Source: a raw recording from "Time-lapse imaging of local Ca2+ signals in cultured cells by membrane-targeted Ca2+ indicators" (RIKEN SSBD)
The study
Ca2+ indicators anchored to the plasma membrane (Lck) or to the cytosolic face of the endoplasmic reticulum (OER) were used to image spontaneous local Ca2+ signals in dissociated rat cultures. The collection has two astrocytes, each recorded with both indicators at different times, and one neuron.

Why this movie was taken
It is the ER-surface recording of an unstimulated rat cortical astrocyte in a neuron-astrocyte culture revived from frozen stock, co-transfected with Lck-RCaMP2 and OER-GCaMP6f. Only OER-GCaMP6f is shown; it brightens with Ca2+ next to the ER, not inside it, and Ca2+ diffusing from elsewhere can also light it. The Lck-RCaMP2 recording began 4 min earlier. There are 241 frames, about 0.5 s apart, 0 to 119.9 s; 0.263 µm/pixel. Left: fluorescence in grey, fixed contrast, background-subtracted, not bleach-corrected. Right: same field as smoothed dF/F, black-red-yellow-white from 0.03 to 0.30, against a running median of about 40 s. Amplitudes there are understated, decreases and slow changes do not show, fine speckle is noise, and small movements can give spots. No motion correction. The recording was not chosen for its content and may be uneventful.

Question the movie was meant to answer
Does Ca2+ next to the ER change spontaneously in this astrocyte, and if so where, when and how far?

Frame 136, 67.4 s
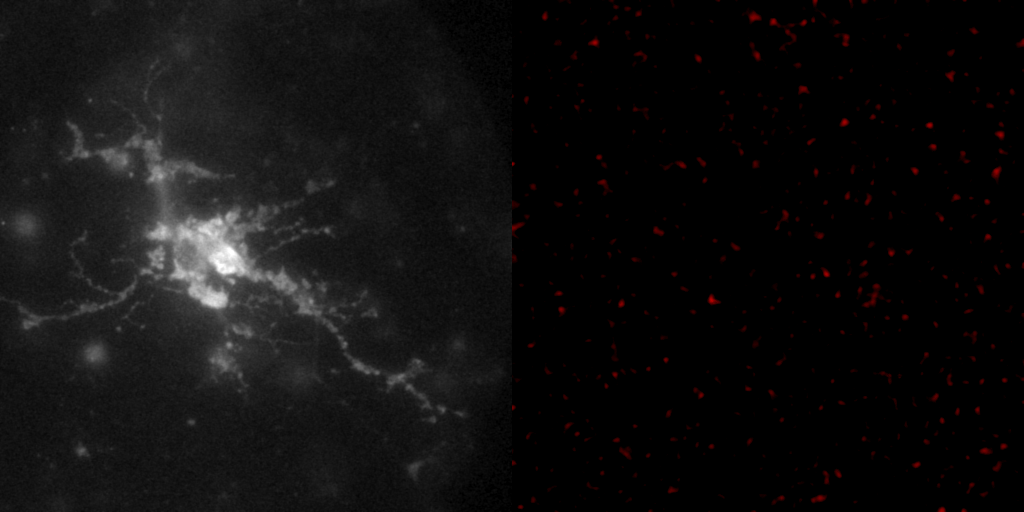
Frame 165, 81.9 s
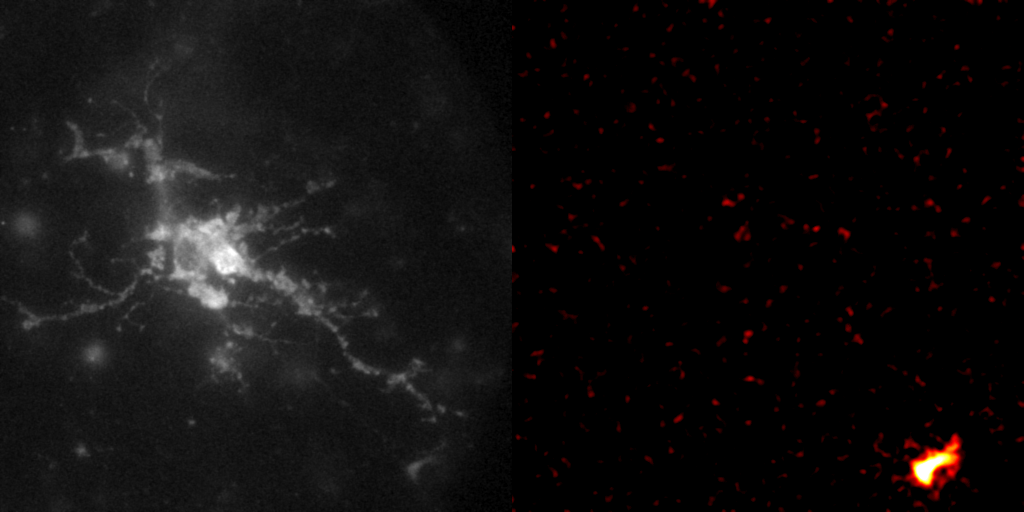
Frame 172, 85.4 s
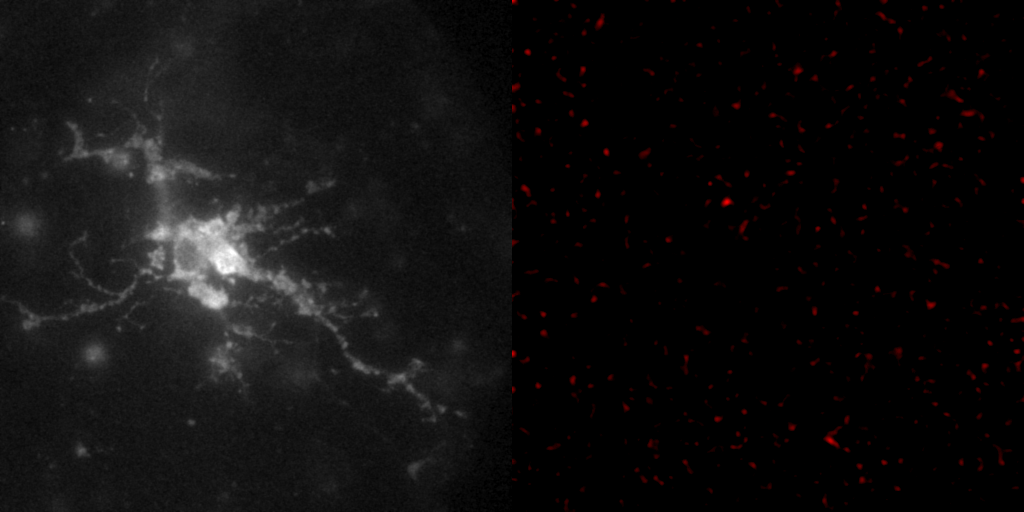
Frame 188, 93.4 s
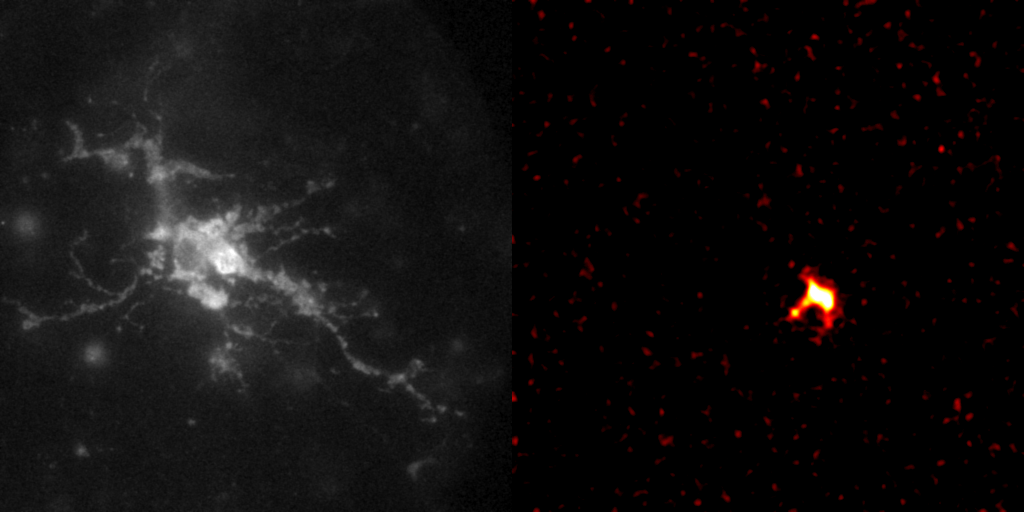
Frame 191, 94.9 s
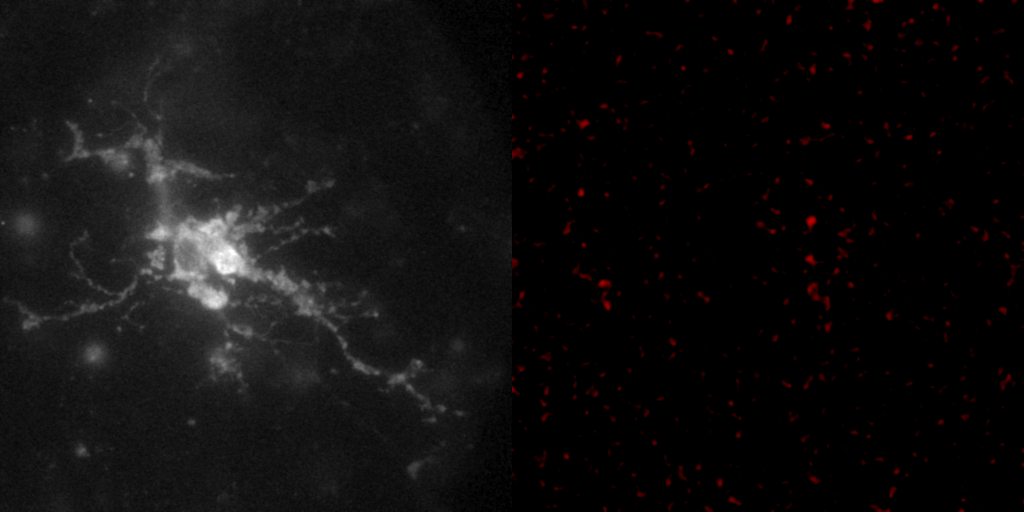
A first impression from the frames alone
One ER-poor branch fires at several places and gives the largest relative rises. In the frames, this one faint branch takes part at 62.9 s (about 50%), at the terminal-like structure at 81.4 s (about 70%), at its origin during the proximal event at 93.4 to 94.4 s, and at its bend at 113.4 s (about 20%). The ER-rich soma shows no broad rise, and its lobule reaches only 13%. Activity and amplitude therefore do not follow the amount of ER. Inference: thin branches have little volume and much membrane, so a small entry or release raises Ca2+ strongly. The alternative is a measurement effect: out-of-focus fluorescence dilutes dF/F in the thick soma, and a small background-subtracted baseline inflates it in faint branches.

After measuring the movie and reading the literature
Separate calcium blips along one thin astrocyte branch
In one two-minute recording of one cultured astrocyte, a thin branch lit up separately at three spots and two of them gave the largest uncorrected proportional calcium rises, but a thin loop on the other side of the cell matches them after background correction and only the branch's end-structure was active again in the second recording of that cell.

Tests this claim needs but cannot get here are a volume fill, simultaneous two-colour imaging, Ca2+-free medium and store depletion. So the cause of the rises is untested. What follows is one cell in two separate 2-min recordings.

In the ER-surface movie the soma stayed silent while processes gave brief local rises. Three events started on the faint branch: lower shaft at frame 127, end-structure at 164, bend at 228 (z 12.7, 39, 7.7). They are visible in single grey frames, without matching movement, and the detector found 16 positive against 1 negative detections. They are confined, not one wave. The reader's fourth event, at the origin, is spill from the proximal event one frame earlier.

Are these the largest relative rises? Raw, two of three branch sites lead 11 compared sites. After local correction they rank second and third (1.68 and 0.98), because a thin left-side loop reaches 1.75, a value that other background choices put at 0.7-0.8. The bend is ordinary. A slope test blind to uniform background favours end-structure and lower shaft (0.88, 0.83) over the ER-rich proximal site (0.27). In absolute fluorescence the end-structure and proximal site are about equal.

Three measurements speak against the wider claim. First, the shaft is so dim that only rises above about 65-130% could be seen. Second, the membrane-indicator movie could have seen shaft rises of 18-26% and saw none; only the end-structure fired again, 1 of 3 sites. Third, the end-structure is not ER-poor: its ER-to-membrane label ratio, 0.33-0.58, matches the proximal site. The left side also fires at several places. Events lie near local OER maxima, but that test loses significance at one setting and most of the maxima are also in the membrane image.

Against the reader's worries: the membrane image makes a separate cell unlikely, with one weak stretch, and dilution does not explain the quiet soma, where local rises of about 6-11% would have shown. Widefield overlap, smoothing and 8-bit display could change amplitudes, especially on the shaft, but not create the events.

Best reading: ordinary microdomain events at swellings on thin processes, with size partly exaggerated by faint baseline. The nearest paper opened, PMC7170846, already shows node-confined events on thin shafts, and reports larger rises in thick branches, opposite to here. Models link surface-to-volume ratio or thin shafts to larger signals (PMC7957061; PMC10013067), but that mechanism is only inference here. What is left as new is one ER-surface example. The record offers no text to compare.

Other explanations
1. Measurement bias as a contributor (about 75%); as the whole explanation (about 15%). For: shaft resting signal is only 6-11 (x1000), so its 5-sd floor is about 65-130% along the shaft and up to 160% locally; only large events can show. The lower-shaft rise runs from 42-58% raw to 218% corrected. In Lck, with floors of 18-26%, the shaft shows nothing. Against: the end-structure, floor 18-24%, still rises about 100%, and the slope test agrees.
2. Soma dilution as the reason for no soma event (about 10%). Against: absolute changes of 25-56 would have reached 5 sd, below the 60-82 at the end-structure and 76-80 at the proximal site. Dilution may still lower the lobule's percentage.
3. Branch or end-structure from another cell (about 10%). Against: Lck continuity. For: the thread is only marginally traceable at 31.6 µm (Lck 8 above background), its tail also approaches the main right arm, and fine filaments cross at the bend.
4. One wave along the branch (under 5%). Against: confined, separated events.
5. Movement, focus or noise (under 3%). Against: checks.
6. This branch is a special hotspot (about 10%). For: 233 px of path against a roughly 2,480 px skeleton, so 3 of about 8 events is a mild post hoc excess (about 0.03 by hand). Against: that skeleton caught only 80 of those pixels, the left side is also multi-site, and Lck shows 1 of 3 sites.

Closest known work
NEAREST, opened: PMC7170846 (passages). Spontaneous Ca2+ events at 2 Hz in fine astrocyte processes, confined to nodes, sometimes spreading along shafts. Same: local events at swellings on thin shafts. Differs: slices, no ER-surface indicator, and relative amplitude was HIGHER in major branches (median 433%) than in the fine domain (316%), against the trend here. Left as new: only an ER-surface example in one cultured cell, with one site seen by both indicators.
PMC7957061 (passages): model; high surface/volume predicts large spontaneous fluctuations by entry. Same idea as the reader's inference, no ER measurement.
PMC10013067 (passages): model with ER in nodes and ER-free shafts, thin shafts giving larger node signals. Simulation only.
PMC6726244 (passages): simulations of fine processes, with experimental peaks of about 200% dF/F.
PMC8533159 (opened; only reference text returned): review of microdomain Ca2+ entry.
PMC7068654 (not opened, abstract): resting Ca2+ predicts the size of astrocyte Ca2+ rises, another possible reason for site differences.

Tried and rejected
- Fixed-ROI percentages alone: values change two- to threefold with background and footprint.
- 'The proximal site has the largest absolute rise': dropped, equal by the common rule.
- 'Events sit on ER concentrations': weakened, significance depends on the prominence setting and most maxima are also in Lck.
- Travelling wave: rejected.
- Origin as an independent site: rejected.
- Automatic skeleton odds (P about 0.002): rejected, only 80 of 233 branch pixels captured.
- Lck corrected values with tiny denominators (such as 3.58): ignored. The Lck frame 14 entry of the common-rule table (-0.06) is invalid because its baseline was too short and overlapped the event; that event itself is real (z 13.6).
- Slow spot at (389,376), frames 25-36, and long-lived tiny spot near (469,230): not counted as events, possibly moving particles.
- Projection, averaging or excerpting: widefield projection can overlay out-of-focus light or another process, mainly at the bend; 8-bit gamma display and smoothing limit precision on the shaft. No path pixel was clipped at zero in sampled frames, about 20-170 saturated pixels lie in the soma, and the events appear in single unaveraged frames, so these could change sizes but not create the events. Two 2-min excerpts cannot give rates.

